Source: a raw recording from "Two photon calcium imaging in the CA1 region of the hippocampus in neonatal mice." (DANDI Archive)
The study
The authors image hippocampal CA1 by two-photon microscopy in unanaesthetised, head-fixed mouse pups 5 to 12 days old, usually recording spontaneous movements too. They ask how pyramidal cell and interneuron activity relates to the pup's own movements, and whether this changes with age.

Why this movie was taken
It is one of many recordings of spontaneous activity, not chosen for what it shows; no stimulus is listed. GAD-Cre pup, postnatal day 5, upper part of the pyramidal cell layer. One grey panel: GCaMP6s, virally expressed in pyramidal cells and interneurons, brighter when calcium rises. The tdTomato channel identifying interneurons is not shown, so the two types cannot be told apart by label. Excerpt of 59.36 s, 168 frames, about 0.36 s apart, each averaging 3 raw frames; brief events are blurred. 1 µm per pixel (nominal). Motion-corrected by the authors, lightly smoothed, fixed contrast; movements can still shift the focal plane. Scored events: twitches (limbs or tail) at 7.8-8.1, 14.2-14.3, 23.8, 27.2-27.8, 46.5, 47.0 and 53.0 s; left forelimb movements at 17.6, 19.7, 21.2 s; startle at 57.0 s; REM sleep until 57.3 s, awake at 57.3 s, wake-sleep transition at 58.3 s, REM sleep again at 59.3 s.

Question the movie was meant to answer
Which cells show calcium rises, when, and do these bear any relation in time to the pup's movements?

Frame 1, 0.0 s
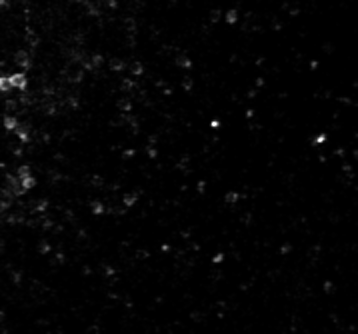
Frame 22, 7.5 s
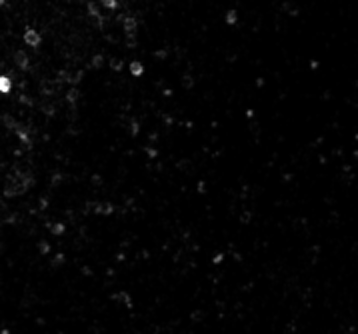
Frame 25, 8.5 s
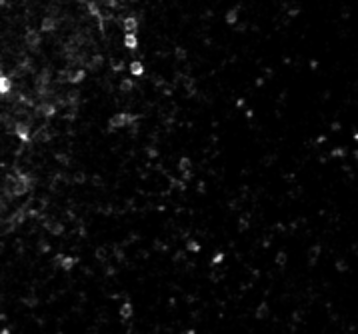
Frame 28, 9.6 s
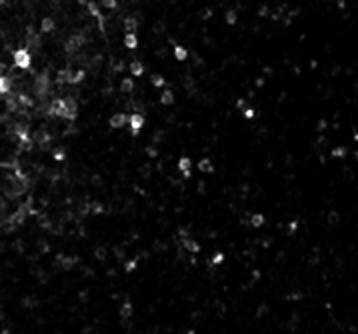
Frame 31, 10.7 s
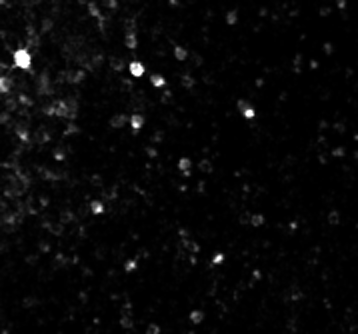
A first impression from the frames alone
The same scattered set of profiles is bright at 0.0 s and again at 22.0 s. Seen: at 0.0 s the inner soma of the touching pair and two separate compact profiles are the most conspicuous active elements. All three are dim in the sampled frames between about 5 and 20 s. At 22.0 s all three are visible again in the same places, just after the 21.2 s forelimb movement. They largely skip the larger events around 9.6 and 23.8 s. Inference: a specific distributed assembly may be recruited twice, once with no movement scored before it in the excerpt and once after forelimb movement. This would mean the event subsets are structured rather than random. Main rival: the focal plane returned to the same depth and revealed the same profiles.

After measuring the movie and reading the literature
Three bright spots light up twice, loosely together
In a 5-day-old mouse pup's hippocampus, three scattered cell-like spots that were bright when the clip began brightened again about 21 seconds later, but not at the same instant and not only together, so this one-minute clip cannot show that they form a fixed group.

What cannot be tested comes first: whether these cells recruit each other repeatedly needs the full 12,500-frame recording, and whether focus shifted needs the interneuron channel. Of the tests that could run, the overall one came out against a structured group.

CA1 at postnatal day 5 is mostly quiet, with bursts in which many cells' calcium rises within seconds. The reader noticed that a soma at the left edge and two isolated profiles are bright at 0 s and again at 22 s. All three of three are indeed raised on both occasions, by 23-62 and 19-40 robust SD, in unchanged positions. A second-occasion rise in one or two frames, slow decay, staggered timing and unresponsive close neighbours make refocusing unlikely.

But none of three is confined to those moments. The edge soma peaks four more times, the far-right profile twice more (once beside twitches), the third once, at 2.5 s. The far-right profile rises at 20.5 s, before the 21.2 s movement; the others at 21.2-21.55 s. Other sites brighten more at 22 s.

Is the shared membership beyond chance? Of 16 sites active at the start, 7 return at 20-22.3 s against 3.0 expected (p=0.012). Under eight definitions applied alike to all events the excess persists, but 1 of 8 reaches p<0.05 uncorrected, and onset-only scoring gives 4 against 2.5 (p=0.22). Three or more shared sites occur in about half of shuffles. Over all pairs of 11 events, overlap is at chance (p=0.29). That overall test is weak, since implanted single repeats were found pairwise but not overall, so a modest subgroup is not excluded. Shared sites do not avoid larger events: 8 of 35 participations, 6.0 expected. One of four other movies shows marginal excess.

Processing matters. The excerpt cuts off the first event's onset and hides any movement before it, and one minute holds too few repeats. Averaging three frames (0.36 s) merges near-simultaneous onsets and could make loosely timed cells look joint, but not create the 0.7-1 s stagger. Display clipping touches only some pixels. The single-plane projection cannot say whether profiles are whole cells.

The best account is ordinary transients noticed after selection. The source describes the bursts and their link to movement; I found no recurrence analysis in the passages read. PMC9762703, which I opened, tested recurring CA1 cell sets at P3-4, so nothing here is established as new.

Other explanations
1. Weakly preferred subgroup shared by the two small events, not the exclusive trio: about 20%. For: consistent small excess. Against: 1 of 8 definitions below 0.05, overall null. The overall test is weak: with 40-80% of the first set implanted it gave p=0.34-0.08, though the pairwise test gave 0.002 each time, so a single repeated pair is not excluded.

2. Focal plane returning to one depth: about 5%. Against: staggered onsets (about 20.5 against 21.2-21.55 s), steep rise and slow decay, and close neighbours going separate ways (the profile 15 px below P1 is 1026 at frame 3 but 19-37 at frames 62-63 when P1 is 594-680; the one below P2 stays at 123-171 through P2's rise). The test that would settle it, the tdTomato channel or raw z reference, cannot be run. My bright-site index (about 1.0 at 0 s, 1.1-1.3 near 22 s) is contaminated by activity and did not respond to the 57 s startle, so it counts for little.

3. Inner soma as spill-over from its brighter neighbour: about 2%. The crops show a distinct ring, bright in frames 1 and 63 and faint in frames 6 and 86 while the neighbour is at 2700-3100. The neighbour is clipped at times.

A forelimb-movement drive of the second event is not exclusive of these. It is untested: one occasion, P2 rises before the 21.2 s movement (about 0.8 s after the 19.7 s one), and none of the three responds to the 17.6 s one.

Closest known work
PMC9762703 (opened, passages), nearest: two-photon GCaMP6s imaging of CA1 pyramidal cells at P3-4, P10-12, P17-19. It tests for recurring cell sets ("motifs") with a matching index and surrogates: 5.9 motifs at P4, 2.5 at P11, 7.0 at P18; repetition 17.8% at P4. Same: region, question, nearly the same age. Different: pyramidal cells only, whole recordings, no particular trio. Left as new here: nothing established; only the identity of three profiles in one minute.

PMC9363116 (opened, passages): source; synchronous events and movement, no recurrence analysis found.

PMC11489827 (opened by keyword): developing CA1 synchrony under hM4Di; nothing on recurring subsets found.

PMC10217913 (not opened; abstract): somatosensory stimulation evokes early sharp waves in neonatal hippocampus; no imaged cell identities.

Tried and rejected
- First overlap run returned nothing; rewritten with a faster shuffle.
- Bright-site focus index and correlation with a baseline image: confounded by activity.
- Trio circular-shift p=0.005: kept as evidence against me but not used as a test, because the trio was selected after viewing.
- Claim in my first draft that shared cells may sit out large events: withdrawn after a check.
- Claim in my first draft that the inner soma's neighbour stays saturated: corrected, it is bright and only at times clipped.
- The decisive test, co-activation over all 12,500 raw frames with the interneuron channel, cannot be run here.
- Literature on recurring neonatal ensembles elsewhere gave nothing closer.

